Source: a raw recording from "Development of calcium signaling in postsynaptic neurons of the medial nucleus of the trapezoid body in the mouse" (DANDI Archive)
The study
The MNTB is an auditory brainstem relay of glycinergic neurons, each driven by a giant glutamatergic synapse, the calyx of Held. The authors image calcium in brainstem slices from mice aged one day to three weeks, spanning hearing onset at about day 12, while giving transmitter receptor agonists or trains of electrical stimuli, to ask how calcium signalling through these receptors changes with age.

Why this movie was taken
It is one of many recordings, not chosen for what it shows, and may be uneventful. A slice from a male mouse at postnatal day 7 receives NMDA, agonist of NMDA-type glutamate receptors; application times and dose are not stored. Widefield GCaMP fluorescence brightens as calcium rises. Left: fluorescence at fixed contrast, not corrected for bleaching. Right: dF/F against the first 40 s, smoothed, roughly corrected for bleaching, background not subtracted; black is -6%, dark grey no change, white +18%. Motion is not corrected: paired light and dark edges suggest tissue movement, slowly darkening cells may be bleaching, and horizontal bands or uniform shifts may be optical. 199 frames, about 3 s apart, 0 to 594.8 s; pixels binned 4x4; scale not recorded; the picture may be rotated or mirrored.

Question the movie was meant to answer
Does calcium in MNTB cells at this age change when NMDA is applied, and if so when, in which cells and for how long?

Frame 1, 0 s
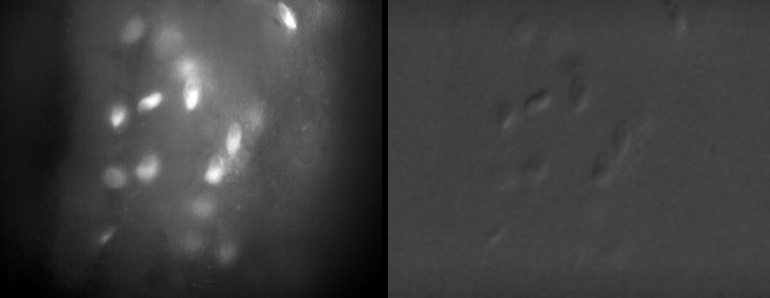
This slice holds MNTB principal neurons, glycinergic relay cells that in the intact brainstem turn excitation from the calyx of Held into well-timed inhibition. At postnatal day 7, before hearing onset, other work finds the calyx already formed and postsynaptic NMDA receptors still abundant; they decline as hearing matures. These receptors admit calcium when agonist and a co-agonist (glycine or D-serine) are bound and depolarization relieves magnesium block. Applied NMDA could therefore raise calcium directly and also by depolarizing the cell enough to open voltage-gated calcium channels, while pumps, exchangers and mitochondria work to clear it. Because the agonist bypasses the calyx's own release, it tests the receiving cell, though receptors on other cells could contribute.

About fifteen oval GCaMP-expressing cell bodies, probably mostly principal neurons, lie scattered through the tissue, some sharp and others blurred because they sit deeper. Their unequal brightness cannot rank resting calcium, since expression and depth also differ. The neurons appear to be at baseline: no soma is filled by a dF/F rise. The paired dark and light edges on several cells run the same way, indicating a slight tissue displacement from the baseline average rather than calcium entry. A response should instead brighten whole somata.

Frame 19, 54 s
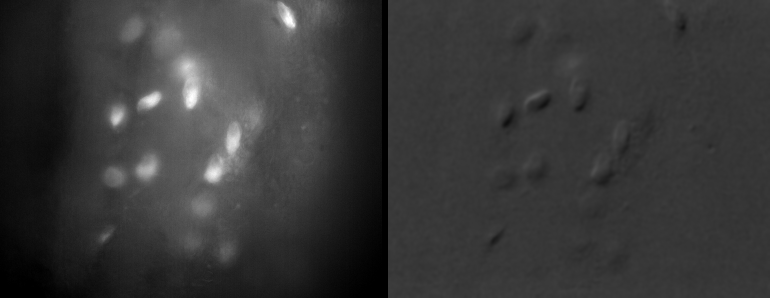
Most neurons look to be at resting calcium over these 54 s: no sharply focused soma fills with a rise, so nothing yet looks like a population response to NMDA, whether because the agonist has not arrived or because any response is too small to separate from movement. The slice itself is creeping. The paired edges on the somata faded by about 18 s and then returned with their polarity reversed, growing steadily to 54 s, as expected if the tissue slides one way through its average baseline position.

The blurred soma next to the upper bright neuron is the exception. It brightens from about 40 s, by roughly a tenth of its signal above the surrounding tissue at 54 s, and it does so across the whole soma while the bright cell touching it does not brighten. Sideways drift would give paired edges, so a small calcium rise is the better reading, although a deep cell sliding toward focus is not excluded. A few other cells, including the small elongated one at the lower edge of the group, look mostly dark, which probably reflects drift or bleaching rather than falling calcium.

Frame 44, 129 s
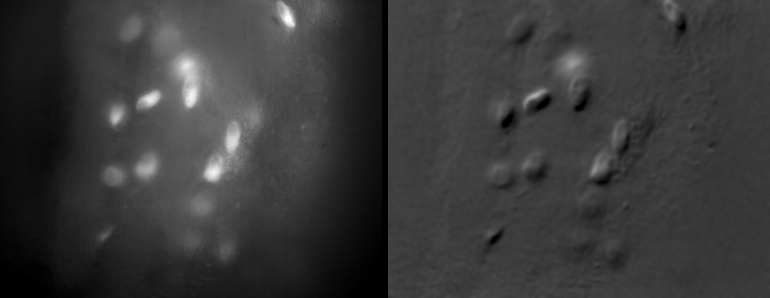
One neuron, the blurred soma just beside the upper bright cell, probably carries raised calcium. It brightens as a whole for about a minute and peaks near 105 s at about 60% above its baseline once the glow of surrounding tissue is set aside; the rise looks much smaller where that glow is included. It then slips slightly to 129 s. The bright neuron touching it only fades, and the drift runs steadily in one direction, so neither movement nor a focus change easily explains a rise that turns over. A climb of a minute suggests entry slowly outpacing clearance, with the two roughly matched afterwards, not a brief burst of spikes.

NMDA reaching the slice should engage receptors on many of these neurons, yet no sharply focused soma shows a comparable uniform rise; they keep paired edges from continuing drift. The deeper cells low in the group darken slightly, probably from bleaching or defocus. One neuron's own slow activity therefore fits better than an agonist response, and there is still no clear population response to NMDA.

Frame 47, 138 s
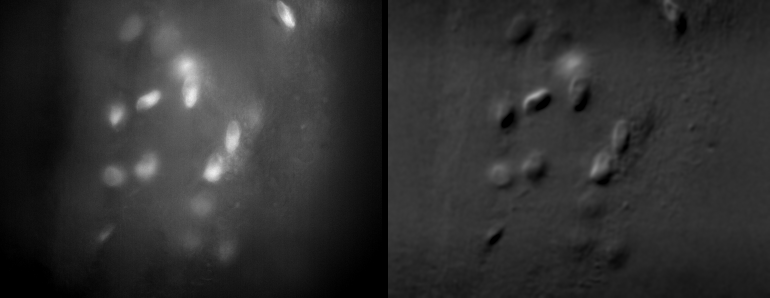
The rounder neuron of the lower-left pair probably begins to take up calcium in these 9 s. Its whole soma gains on its surroundings from about 126-130 s, reaching roughly 14% above its baseline signal by 138 s, a modest rise that is easy to miss because broad bands of dimming cross the field at the same time. The dimming reaches cell-free areas too, so it is probably optical and not calcium leaving cells, and the soma's gain relative to the tissue around it survives it.

Its neighbour and the other sharp somata keep their paired drift edges without filling in, so this is one cell's calcium entry, not yet a population response. Either NMDA has reached this cell first or it has become active by itself. The blurred soma beside the upper bright cell stays raised, only slightly below its peak, so entry and clearance are still nearly balanced there.

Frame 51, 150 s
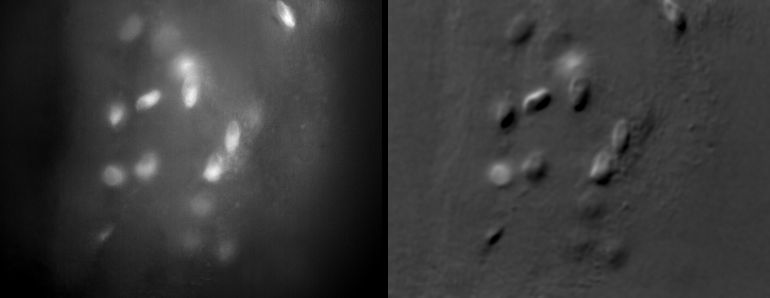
The rounder neuron of the lower-left pair is taking up calcium and accelerating. Its whole soma fills frame after frame from 138 to 150 s, with its signal above the surrounding tissue growing from about 14% to about 45% over baseline and still climbing. The recovery of the dimmed background explains little of this. Drift is also a poor explanation, because the rise is nearly uniform across the soma and the adjacent neuron keeps its paired edges unchanged.

GCaMP responds within about a second or less, so a climb over 12 s or more suggests entry slowly outpacing clearance. NMDA receptors gradually engaged by arriving agonist, with voltage-gated channels adding calcium, would fit. Spontaneous activity in one cell remains possible, since the other sharp somata do not join in. The blurred soma beside the upper bright cell simply holds its level, so there is still no population response.

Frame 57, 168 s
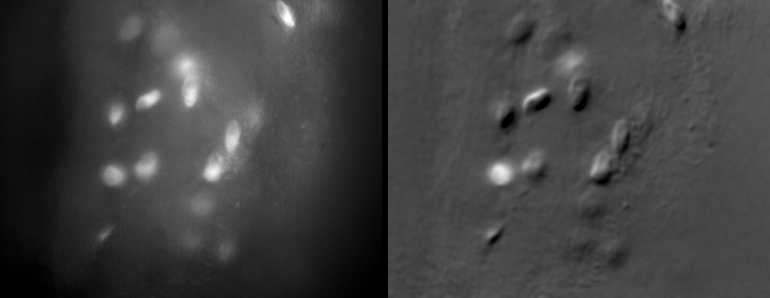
Calcium entry now spreads to several neurons almost together. The rounder cell of the lower-left pair, which led, climbs from about 45% to more than double its baseline signal by 168 s, and held or rose even while bands of dimming crossed the whole slice at 153-159 s. Between about 156 and 162 s three others turn upward: its partner, the small elongated cell at the lower edge, and the faint blurred soma beside the central bright pair. By 168 s each has gained about a fifth to a third over its level just before. The drift is slow and smooth through these seconds, so a tissue shift cannot produce these abrupt turns.

Diffuse tissue light also starts rising from about 160 s. Separate neurons starting within a few seconds of one another fit NMDA reaching the slice at about this time better than isolated spontaneous activity; in other NMDA and AMPA recordings of this study the tissue also begins to brighten at about 155-170 s. The round cell's earlier start remains unexplained, by earlier access or its own activity. The blurred soma beside the upper bright cell stays level, and most other cells show no clear rise.

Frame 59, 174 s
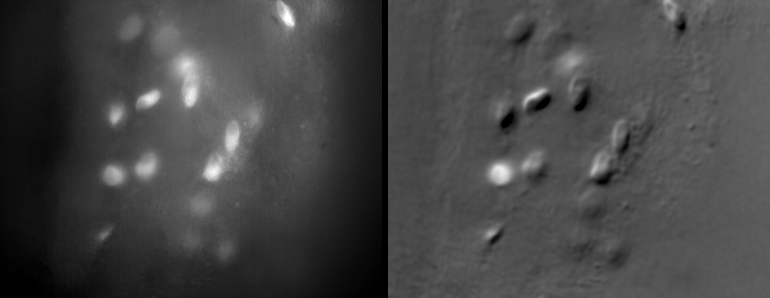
The rounder neuron of the lower-left pair reaches its calcium peak at about 171 s, at roughly twice its baseline signal, and is level or just past it by 174 s. Entry and clearance have therefore come into balance about 45 s after its rise began, which fits continued receptor activation better than a single burst of spikes.

The newer recruits are still gaining. The small elongated cell at the lower edge climbs fastest, while the partner and the faint blurred soma beside the central bright pair add a little more. These gains exceed the lift of their surroundings, so they are probably real calcium entry.

The diffuse light continues to rise, including over tissue without sharp cells. It lifts the dim side of the slice more than the bright somata, which a brighter lamp would not do. Calcium in out-of-focus neurons and their processes is a likely source, though light from the bath or solution is not excluded. The drift-edged sharp neurons show no clear entry.

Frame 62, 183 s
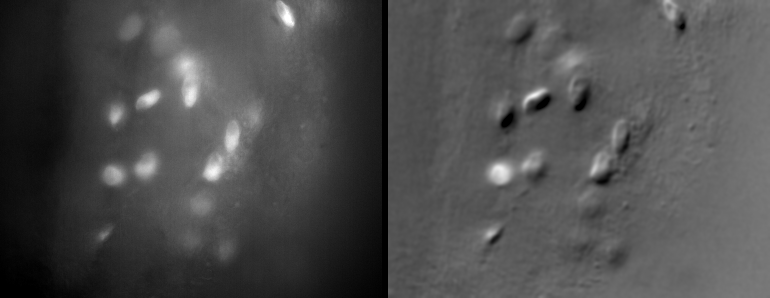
The rounder neuron of the lower-left pair has begun to clear calcium, very slowly: it is a few percent below its 171 s peak and still about double its baseline. The small elongated cell at the lower edge keeps gaining and stands about half above its level at the start, while the partner and the faint soma beside the central bright pair level off. Persistence this long still fits continued NMDA-receptor activation with voltage-gated channels contributing.

Another recruit appears. The lower of the two blurred somata at the upper end of the group starts to brighten over its surroundings, and the blurred soma below the central bright pair stops darkening and turns upward. The blurred soma beside the upper bright cell starts to fall.

The smooth brightening of the far side of the slice goes on building from 174 to 183 s. It has no cellular outline, but it began with the cells' responses and does not scale with resting brightness as a lamp change would. Diffuse calcium light from deep cells and neuropil is therefore plausible; a bath or optical source cannot be ruled out.

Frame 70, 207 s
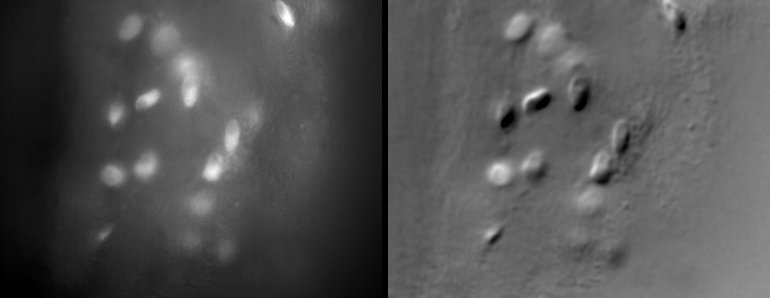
More neurons are now taking up calcium, making this a clear multi-cell response. The two blurred somata at the upper end of the group rise fastest: the lower of them had just started, the uppermost follows from about 186 s, and by 207 s both stand roughly 60% above baseline. The blurred soma below the central bright pair climbs more slowly, to about a quarter above baseline. All three also brighten in raw fluorescence and are still rising. The drift is slow and smooth, arguing against movement or refocusing.

Clearance now exceeds entry in the cells that started earlier. The round neuron has lost about a quarter of its rise since 183 s, and its partner and the small elongated cell have just passed their peaks, at about 24% and 57%. Receptor desensitization could contribute. The blurred soma beside the upper bright cell fades as well.

Recruitment of separated cells over tens of seconds fits NMDA reaching them unevenly or engaging different receptor numbers, although their own activity may contribute. The strongest responders are mostly out of focus; sharp, bright cells near a slice surface may be less healthy, or drift may be hiding small rises in them.

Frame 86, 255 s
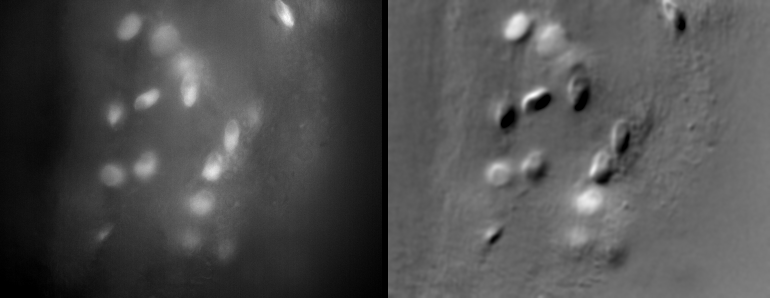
Calcium is now moving in opposite directions in different neurons. The blurred soma below the central bright pair and the two upper blurred neurons climb to their peaks at about 243-246 s, each with roughly 85-125% more signal above the surrounding tissue than at rest, and then level off. The deep cell just below the first goes from about baseline to about 40% above it, a whole-soma rise that marks another recruit. Its darker neighbour does not follow, so a general refocus is unlikely.

The round neuron, which led, falls by roughly half over the same period, and its partner and the small elongated cell also decline, so clearance now outpaces entry there. Receptor desensitization, calcium-dependent inactivation or slower firing could reduce entry; bleaching alone would not single out these cells. The faint soma beside the central bright pair holds a plateau about 30% above baseline. The blurred soma beside the upper bright cell also fades further.

This staggering argues against one synchronous network burst. Uneven NMDA arrival or receptor engagement, with each cell then rising and recovering on its own schedule, fits better, though independent slow activity may add to it.

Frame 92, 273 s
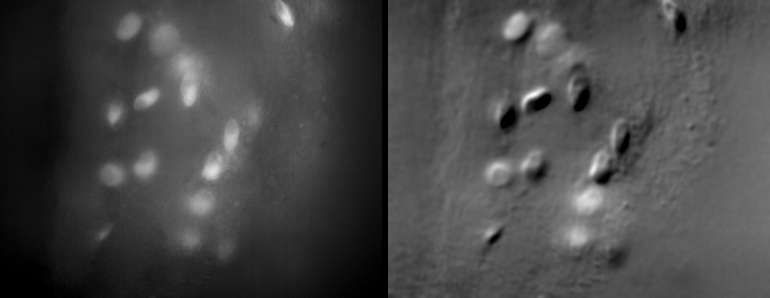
The deep neuron low in the group gains calcium fast: its signal above the surrounding tissue goes from about 40% to about 80% over baseline between 255 and 273 s, which confirms it as a late recruit. It climbs even as the whole field dims slightly at 270-273 s, and its darker neighbour stays dark, so neither illumination nor a general refocus explains it.

The cells that peaked at about 245 s are now clearly falling. The soma directly above the late recruit and the two upper blurred neurons each lose about a quarter or more of their rise, the uppermost one most, and much more than the shared dimming can account for. Clearance therefore exceeds entry in these earlier responders, as it already did in the round cell, which declines further but more gently.

Adjacent neurons peaking at different times again fits cell-by-cell NMDA engagement better than shared synchronous firing, although independent activity remains possible. The sharp somata still show only drift edges.

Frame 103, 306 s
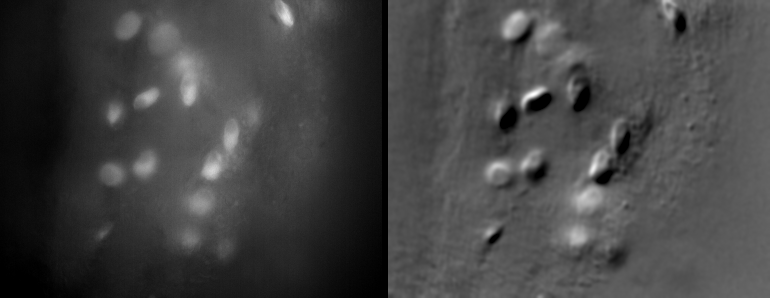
All the clearly responding neurons are now clearing calcium, and no new cell is recruited. The late recruit low in the group crests at about 285 s and then eases to roughly 85% of its peak by 306 s. The blurred soma above it loses over a third of its remaining rise between 273 and 306 s, and the two upper blurred neurons lose about a third. The round neuron and the small elongated cell tail off more slowly, closer to baseline.

Decline over tens of seconds is far slower than GCaMP's own decay, so some entry probably persists while pumps and exchangers gain on it. NMDA washing out, receptors desensitizing or firing slowing would all look like this, and bleaching contributes. Because neighbouring cells fall by different amounts and at different times, a uniform optical change cannot explain it. The sharp somata still show no separable response.

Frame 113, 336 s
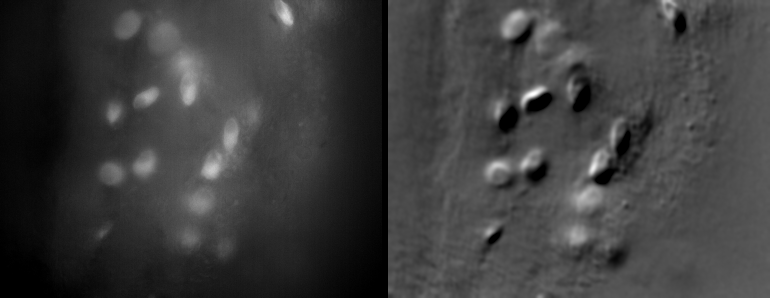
The responding neurons keep clearing calcium, and none has visibly joined them. The late recruit low in the group, which had barely eased by 306 s, loses over a quarter of its rise by 336 s, and the blurred soma above it more than a third. The uppermost neuron also falls, its fill giving way to a more edge-like pattern as the calcium signal shrinks and the tissue displacement shows through. The slice is still creeping at a steady pace, but silent neighbours riding on the same tissue fade only by bleaching, so movement does not explain the larger losses.

None of these three is back to baseline, and the round first responder declines gently, still somewhat above it. Entry therefore probably continues at a reduced rate, with clearance ahead. Now that the late recruit is falling too, a shared waning of NMDA drive, through washout or desensitization, becomes somewhat more plausible, although slow extrusion after a large calcium load, or residual bleaching or defocus, could contribute.

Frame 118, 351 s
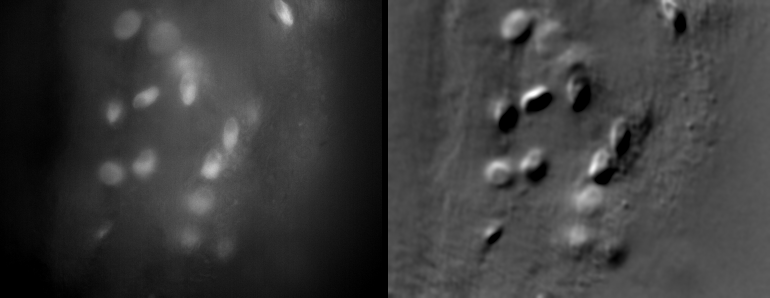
The responding neurons continue the same slow calcium clearance over these 15 s, with no new recruit and no second rise. The late recruit low in the group, the blurred soma above it and the uppermost neuron each lose a little more and still stand clearly above baseline, while the round first responder falls only slightly.

Clearance is therefore only modestly ahead of entry, probably because some NMDA-receptor or voltage-gated entry persists at a reduced rate. Slow release of calcium taken up by mitochondria during the earlier load could prolong the signal in the same way. The slice is still sliding at the pace it has kept since the start, now by about a quarter of a soma's width from its baseline position, and that displacement contributes to what remains, especially the rim-like signal of the round cell. These remnants are therefore not a clean measure of residual calcium.

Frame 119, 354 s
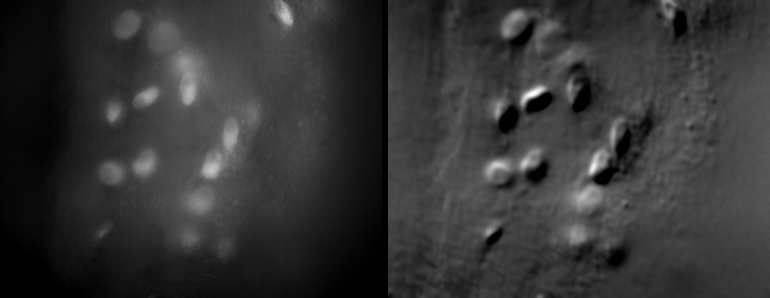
The neurons show no new calcium event in these 3 s. The blurred soma below the central bright pair and the late recruit beneath it still stand above baseline across most of their somata. Their very slight dimming is shared with the surrounding cell-free tissue, which darkens most in broad bands toward the edges of the field, so it is probably optical and not a sudden step in calcium clearance.

The round first responder carries a bright crescent on one side and a dark edge on the other, with its centre close to the level of nearby tissue. Much of that pattern is displacement. Allowing for it, the cell keeps a small excess, less than a fifth of its peak rise, concentrated at its rim; slight swelling of the soma or a change of focus could also give such a rim. The two lower somata, filled rather than edged, are better evidence for lingering calcium, consistent with weak continued entry or slow extrusion.

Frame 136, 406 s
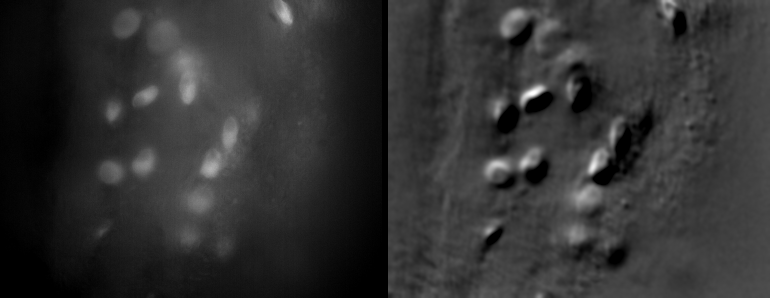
The responding neurons are at most losing calcium slowly, and none starts a new rise over these 52 s. The late recruit low in the group and the two upper blurred neurons fade slightly more than the silent neurons do, while the blurred soma below the central bright pair and the round first responder fade no more than the silent ones. Both lower somata still stand above the surrounding tissue, about two to three minutes after their peaks. Part of the dimming is shared with cell-free tissue around 397-406 s, so the true calcium loss is smaller than it looks.

Such a long tail is slower than GCaMP's own decay. It probably means that weak entry through NMDA receptors or voltage-gated channels persists, or that mitochondria are returning stored calcium, with pumps and exchangers only slightly ahead. A lasting focus offset could produce the same remnant.

The round first responder keeps its crescent and dark rim, and the sharp neurons' dark edges deepen slightly, as continued slow drift and bleaching would make them; small calcium changes in those cells would be hidden.

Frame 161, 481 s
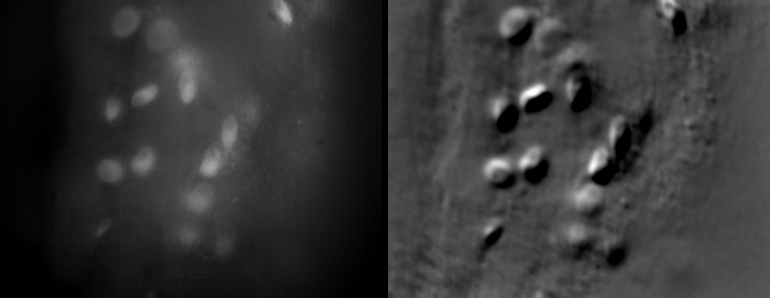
The neurons show no new calcium event over these 75 s. None fills with a fresh rise, and the earlier responders mostly fade no faster than the silent neurons, so little of their remaining decline can be read as calcium clearance. The blurred soma below the central bright pair holds best, and the late recruit beneath it fades about as much as the silent cells. Both remain somewhat brighter than nearby tissue more than three minutes after their peaks.

A remnant this flat could mean that weak residual entry, or calcium returning from mitochondria, balances extrusion. However, the slice has kept sliding at about the same pace and by 481 s lies more than a third of a soma's width from its baseline position. The soma below the pair now looks brighter on the same side as its drift-edged neighbours, so displacement, with a possible focus offset, probably contributes. The round first responder likewise keeps only its crescent and dark rim.

The sharp neurons' edges look steady mainly because their dark sides are already at the bottom of the display. A large new rise in those cells should still have been visible as whole-soma brightening, and none appears.

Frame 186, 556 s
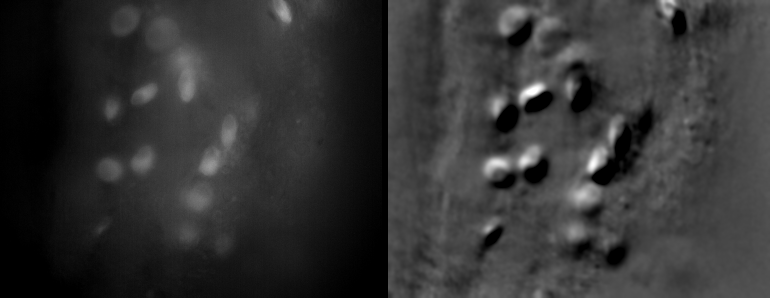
The neurons are in a quiet steady state, with no new calcium rise over these 75 s. The blurred soma below the central bright pair and the late recruit beneath it stay slightly brighter than nearby tissue, and the late recruit fades a little, no faster than the silent cells. The round first responder keeps its bright crescent and dark rim, with no renewed filling.

Five minutes after the strongest responses, a remnant that fades no faster than bleaching is increasingly hard to explain as calcium still being pumped out. Displacement from the baseline position, perhaps with a focus offset, now seems the likelier main cause. A small maintained entry, balanced by pumps and exchangers, remains possible.

The slice is still creeping at its usual pace. Following the cells as they move, none shows a whole-soma rise, so the absence of a sizeable event does not depend on the tissue being still. NMDA drive has probably waned, or the receptors have desensitized; without application times, the two cannot be separated.

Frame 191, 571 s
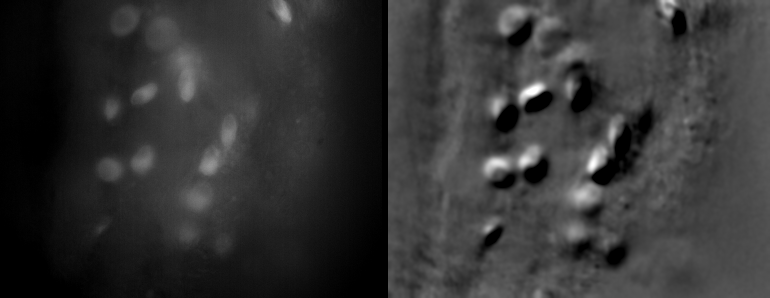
The neurons stay in the same quiet state over these 15 s: no soma fills with a new calcium rise, and none of the earlier responders measurably declines. The blurred soma below the central bright pair and the late recruit beneath it keep their faint excess over nearby tissue, and the round first responder keeps its crescent and dark rim.

A remnant this constant again favours displacement or a focus offset, although a small calcium entry matched by pumps and exchangers would look the same. The slice still creeps, but by only about a hundredth of a soma's width in this time, too little to show. A sizeable calcium event lasting more than a few seconds in these cells should therefore have been visible, whereas a small maintained elevation would still be hidden by the edges. Nothing here indicates renewed NMDA drive, and whether the drive ended by washout or by receptor desensitization remains undecided.

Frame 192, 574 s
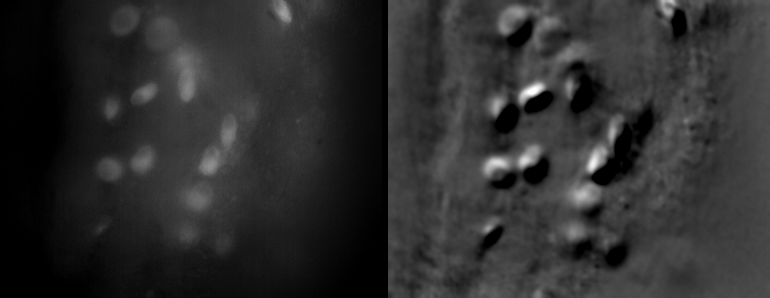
The neurons show no calcium change over these 3 s. No soma fills, the blurred soma below the central bright pair and the late recruit beneath it keep their faint excess, and the round first responder keeps its crescent and dark rim. The only difference is a very slight dimming of the whole field, bright tissue and dim margins alike. It follows no cell outline and leaves the somata's own patterns intact, so it is probably a small fall in illumination and not calcium leaving cells.

The lack of change supports the quiet state described at 571 s, in which any remaining entry is matched by extrusion or the remnants are mostly displacement or a focus offset. Three seconds is too short to separate these, and nothing suggests that NMDA drive has resumed.

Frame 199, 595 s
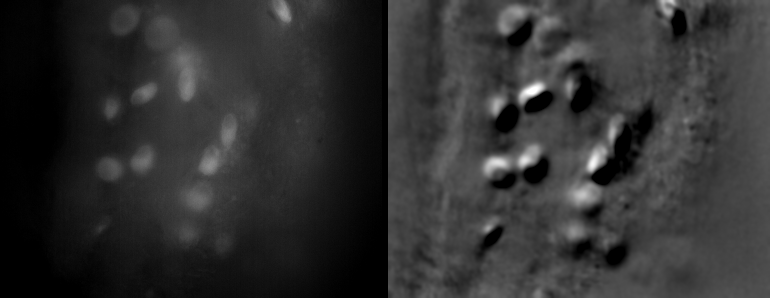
The neurons end the recording in the same quiet state, with no calcium rise or measurable fall from 574 to 595 s. The blurred soma below the central bright pair and the late recruit beneath it keep their faint excess, and the round first responder keeps its crescent and dark rim. The slice is still creeping slowly, by almost half a soma's width since the start. The field brightens and dims very slightly without cell outlines, which is probably optical.

Over the whole movie, eight neurons showed probable slow calcium rises linked to the population response: the round cell from about 126-130 s; its partner, the small elongated cell and the faint soma beside the central pair from about 155-162 s, together with diffuse tissue light; then the two upper blurred cells and the one below the pair from about 175-190 s, and the late recruit from about 200 s. A ninth, beside the upper bright cell, rose alone from about 40 s. All declined over minutes. NMDA-receptor engagement beginning near 160 s, with voltage-gated entry added, is the likeliest cause of the main wave, but without application times it is not proven, and the first two cells may have been active by themselves. Drift and bleaching hide small changes in the other cells, so their silence does not show that they lack NMDA receptors, and the remnants cannot show whether calcium fully returned to rest.

